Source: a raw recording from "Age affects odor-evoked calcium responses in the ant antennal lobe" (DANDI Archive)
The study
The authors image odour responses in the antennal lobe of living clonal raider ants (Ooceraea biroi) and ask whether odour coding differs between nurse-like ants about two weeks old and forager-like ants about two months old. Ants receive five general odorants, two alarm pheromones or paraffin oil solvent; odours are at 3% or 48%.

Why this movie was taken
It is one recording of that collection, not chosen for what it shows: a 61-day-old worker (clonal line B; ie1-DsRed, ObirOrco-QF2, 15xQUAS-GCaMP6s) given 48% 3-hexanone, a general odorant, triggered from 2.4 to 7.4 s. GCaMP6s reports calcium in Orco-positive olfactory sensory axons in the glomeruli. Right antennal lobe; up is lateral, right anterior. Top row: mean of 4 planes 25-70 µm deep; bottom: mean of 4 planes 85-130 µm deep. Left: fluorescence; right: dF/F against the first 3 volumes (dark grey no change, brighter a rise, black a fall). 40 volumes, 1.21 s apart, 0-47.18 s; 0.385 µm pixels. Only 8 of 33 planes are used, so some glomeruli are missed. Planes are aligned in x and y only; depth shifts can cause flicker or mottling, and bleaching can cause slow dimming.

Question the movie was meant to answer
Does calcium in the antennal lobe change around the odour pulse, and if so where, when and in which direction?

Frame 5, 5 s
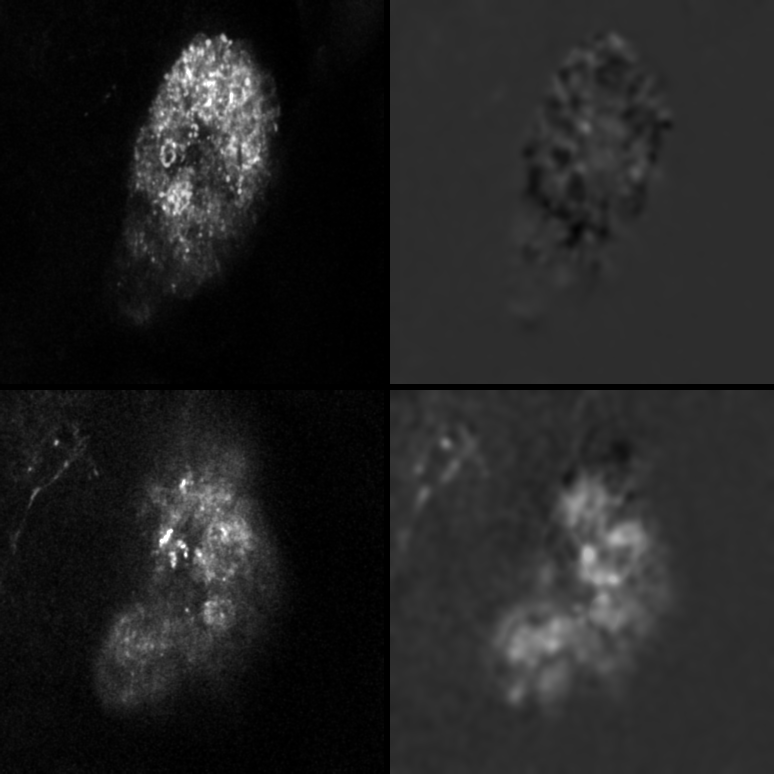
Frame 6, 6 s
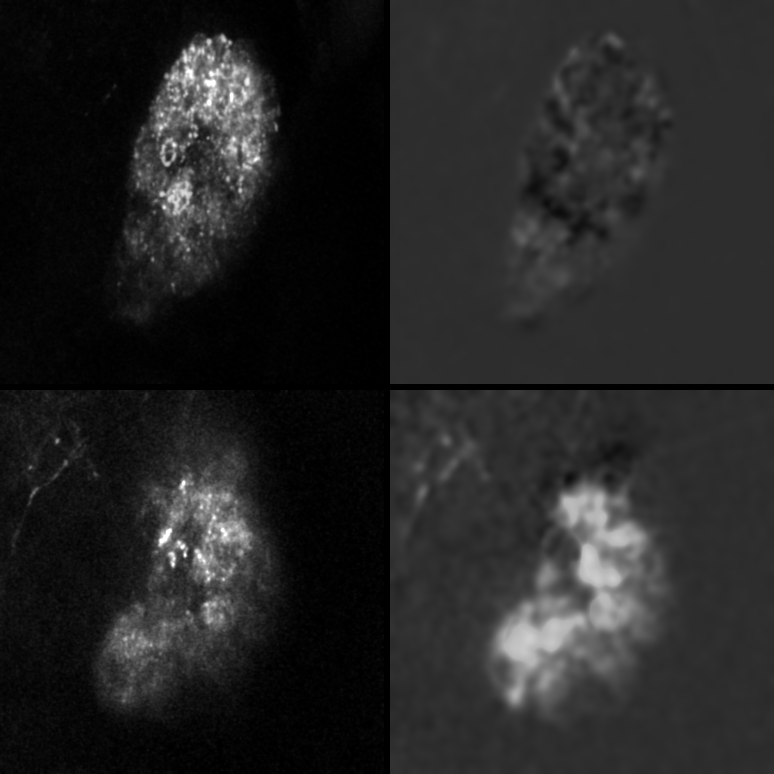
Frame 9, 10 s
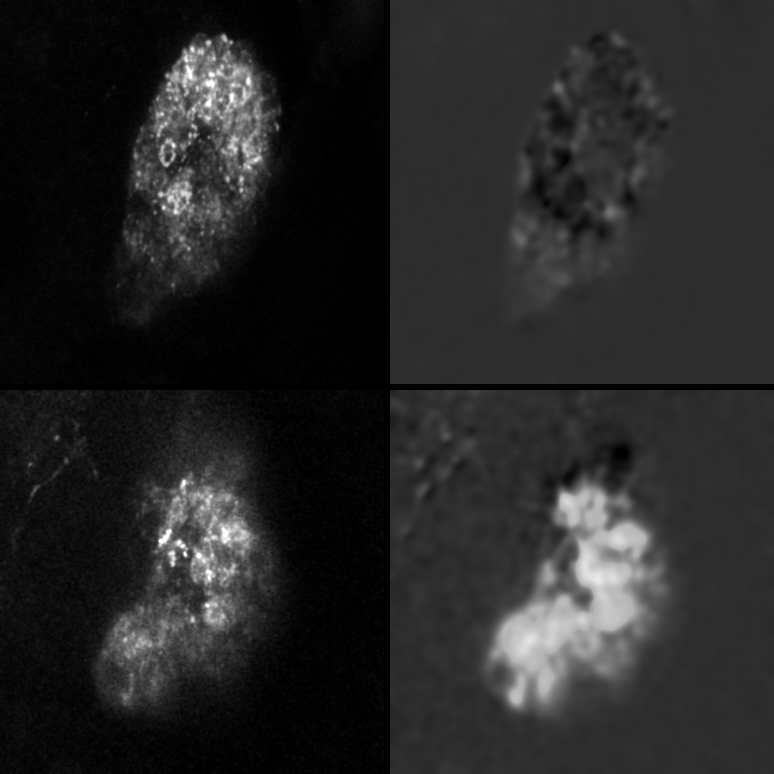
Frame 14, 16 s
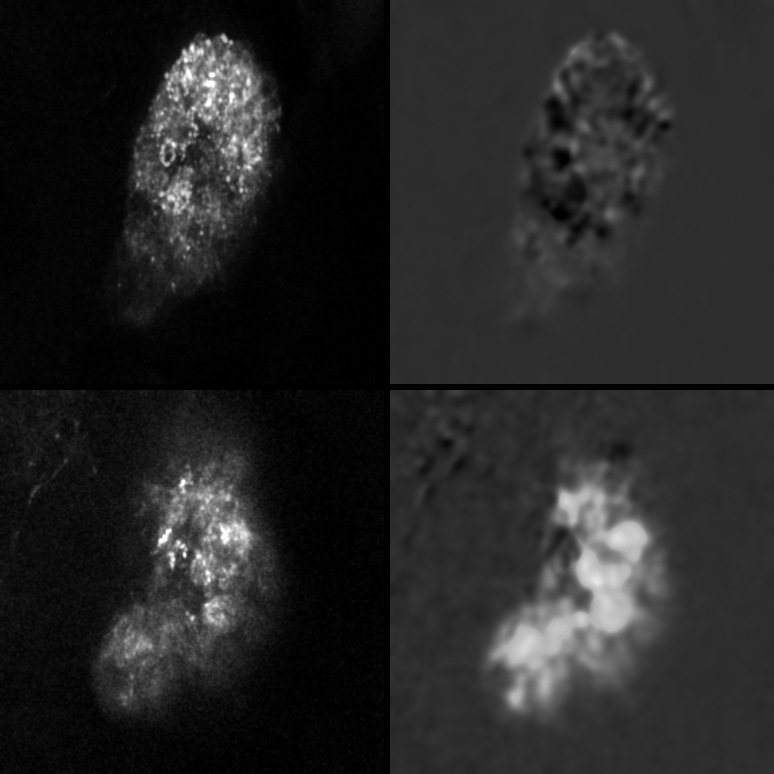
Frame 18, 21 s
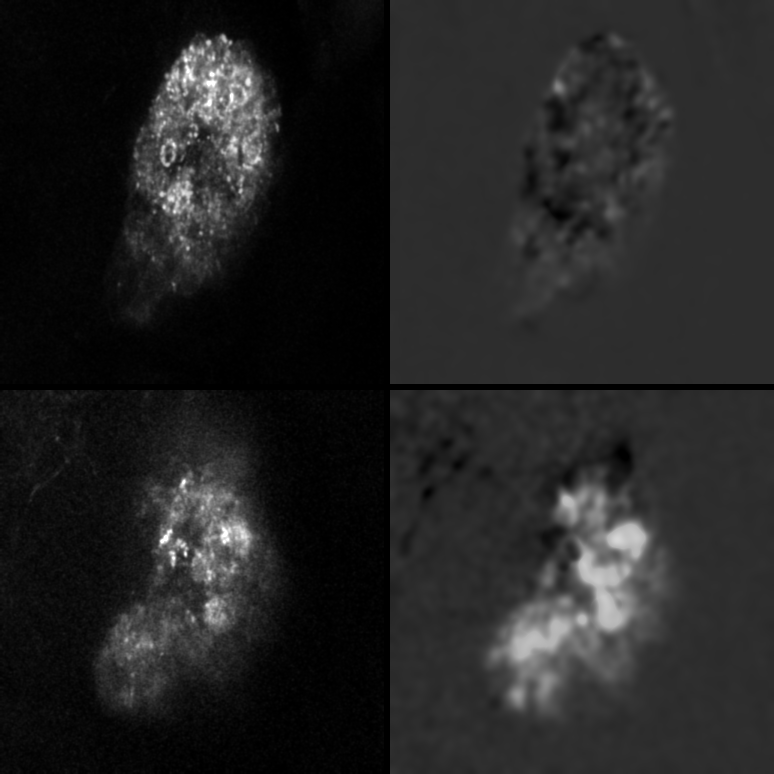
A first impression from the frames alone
The most anterior input is among the first to rise and the last to recover. Seen: at 4 s the most anterior group and the medial group already stand out in dF/F, while the central core between them barely does. The anterior group still gains after the pulse, loses little to 33 s and is the strongest compact rise at 47 s. The central core was as bright at 10 s but fades to a thin remnant. The notes explain the persistence but do not link it to early onset. Known: a more sensitive receptor crosses threshold earlier as odour arrives and stays driven longer as it clears. Inference: this 'first in, last out' order fits high sensitivity better than slow calcium clearance, which would lengthen the tail without advancing onset. The lead is only one volume, and an earlier note found half-rise times less than one volume apart, so the onset half is weak. Notes also report a long rise at or beside this site after ethylpyrazine, which argues for a broadly sensitive input or a terminal property.

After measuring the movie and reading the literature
One smell input rises first and fades last
In 3 of 4 recordings (2 of 3 old raider ants) of the smell 3-hexanone, a spot at the front of the smell centre was among the first to brighten and the last to fade, but why it does so was not tested.

What could not be tested comes first: no 3% 3-hexanone recording, no brief pulse, no single planes and no odour measurement at the antenna were available. The cause is therefore inferred.

The pattern itself is seen in 3 of 4 recordings with 48% 3-hexanone, from 2 of 3 old ants. In the main movie an anterior site in the deep lobe has risen by 0.27-0.32 at 4 s, against 0.11 for the lobe, and crosses dF/F 0.2 at 3.1-3.3 s when the other inputs' median is 4.1 s. At the end it holds the two largest rises, 0.62 and 0.49, against 0.14, although its peak ranks only sixth and thirteenth of 29. Four ways of cutting the lobe into ROIs give the same first place in both onset and tail. Its lead over the next ROI is sometimes only 0.02 s, so "among the first" is right and "the first" is not secure.

The same ant's second trial agrees, with one segmentation in which another ROI leads. In a second ant a corresponding spot rises alone at 5 s, 0.5-0.8 s before any other ROI, more than the 0.33 s that plane order can explain; it is also that ant's largest responder. In the third ant, responses are weak and the strong anterior ROIs are neither first nor last. Matching between ants is by position only. Averaging four planes mixes glomeruli and depth shifts, and the display clips up to 9.9% of samples in one anterior ROI; these could change ranks in the first ant but not easily the second ant's lead.

High sensitivity would explain early onset and late recovery together, and some correlations favour it. But the site is slow to reach its peak and its half-rise is not early, and in the main ant early inputs are not reliably the lasting ones. Ethylpyrazine, in one trial of this ant, excites an anterior site that starts later, at about 6 s, yet barely decays. That separates tail from onset if it is the same glomerulus. The local patch fits best at a 5 µm shift that makes the sites coincide (overlap 0.88), but whole-lobe alignment gives only 0.2. I favour low threshold plus slow termination at 45%, with sensitivity alone at 30%.

The nearest paper is the source: it reports slower 3-hexanone decline in PG_b of old ants. Prolonged responses are also known in ant projection neurons and fly receptor neurons. What remains new is the pairing of early onset and long tail at one anterior site.

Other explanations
1. High sensitivity alone (first reader), about 30%. For: early absolute onset and long tail together in 3 of 4 recordings; not the largest peak in this ant. Against: half-peak time is not early (ranks 10 and 28 of 29; 9 and 12 in the repeat; 5 of 27 in the second ant); late climb; ethylpyrazine pairs a longer tail with later onset. Across ROIs onset hardly predicts tail in this ant: rho 0.30 (p 0.12) and 0.10 (p 0.62). Measurements in its favour: early against tail/peak in main, rho 0.37, p 0.048; second ant, rho 0.60, p 0.001 for absolute values and 0.47, p 0.013 for scaled ones at 5 s (but -0.24, p 0.24, at 6 s). Concentration test not run.
2. Slow clearance or terminal calcium alone, about 8%. For: tail. Against: does not advance onset.
3. Amplitude, about 10%. For: the second ant's site has the largest peak (rank 1) and its f5/peak ties another ROI at 0.14. Against: peak ranks 6 and 13 in main, 3 and 4 in the repeat.
4. Depth motion, plane timing, clipping or bleaching, about 7%. For: rim flicker at 4 s; narrow lead over the runner-up in main; clipping. Against: monotonic rise, same place in two trials, and a 0.5-0.8 s lead in the second ant, beyond the 0.33 s plane span. Uncorrected bleaching would shorten tails.

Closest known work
Nearest: PMC11265976 (opened), same data; slow decline of the 3-hexanone response in PG_b of old ants. What is left as new: early onset and long tail at one anterior site in 3 of 4 recordings, and its long response to ethylpyrazine if it is the same site.
PMC2841603 (opened): Camponotus projection neurons; varied times to peak, some after stimulus end, and prolonged tonic components. Differs in cell type and 1 s pulses; no onset-tail link in the passages read.
PMC4735300 (opened): Drosophila Or42b neurons fire for minutes after brief exposure to some odorants, likened there to pyrazine ligands of Or33a and Or59b. Close to the ethylpyrazine plateau; differs in species and in recording spikes.
PMC5960692 (opened): Drosophila ORN axons; on, off and prolonged odour- and glomerulus-specific calcium responses; onset not ranked in the passages read.
PMC6581506 (opened): ORN terminal calcium sustained while firing adapts; bears on the terminal rival.
PMC6397951 (opened): glomerulus-specific onset latencies in mouse juxtaglomerular cells; a different cell type; no tail link seen.
PMC5684307, PMC6692051 (not opened, abstracts only): primacy coding by earliest receptors.

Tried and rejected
General rule that early inputs last longest: not significant in either trial of the main ant for absolute values; mixed elsewhere. Half-rise time as evidence for the lead: shows none. Amplitude as sole cause in the main ant: not the largest peak. Dismissing the runner-up as motion: not justified, it keeps rising. Treating Dice 0.84 as proof of one site: withdrawn, it ranges 0.19-0.88 with the alignment used. The same-ant 3-hexanone repeat itself gives 0.45-0.73, so overlap is a blunt test here. Decay constants over frames 12-20: too noisy, and over frames 12-40 affected by the depth jump in the repeat. Not possible: per-plane timing, 3% 3-hexanone.

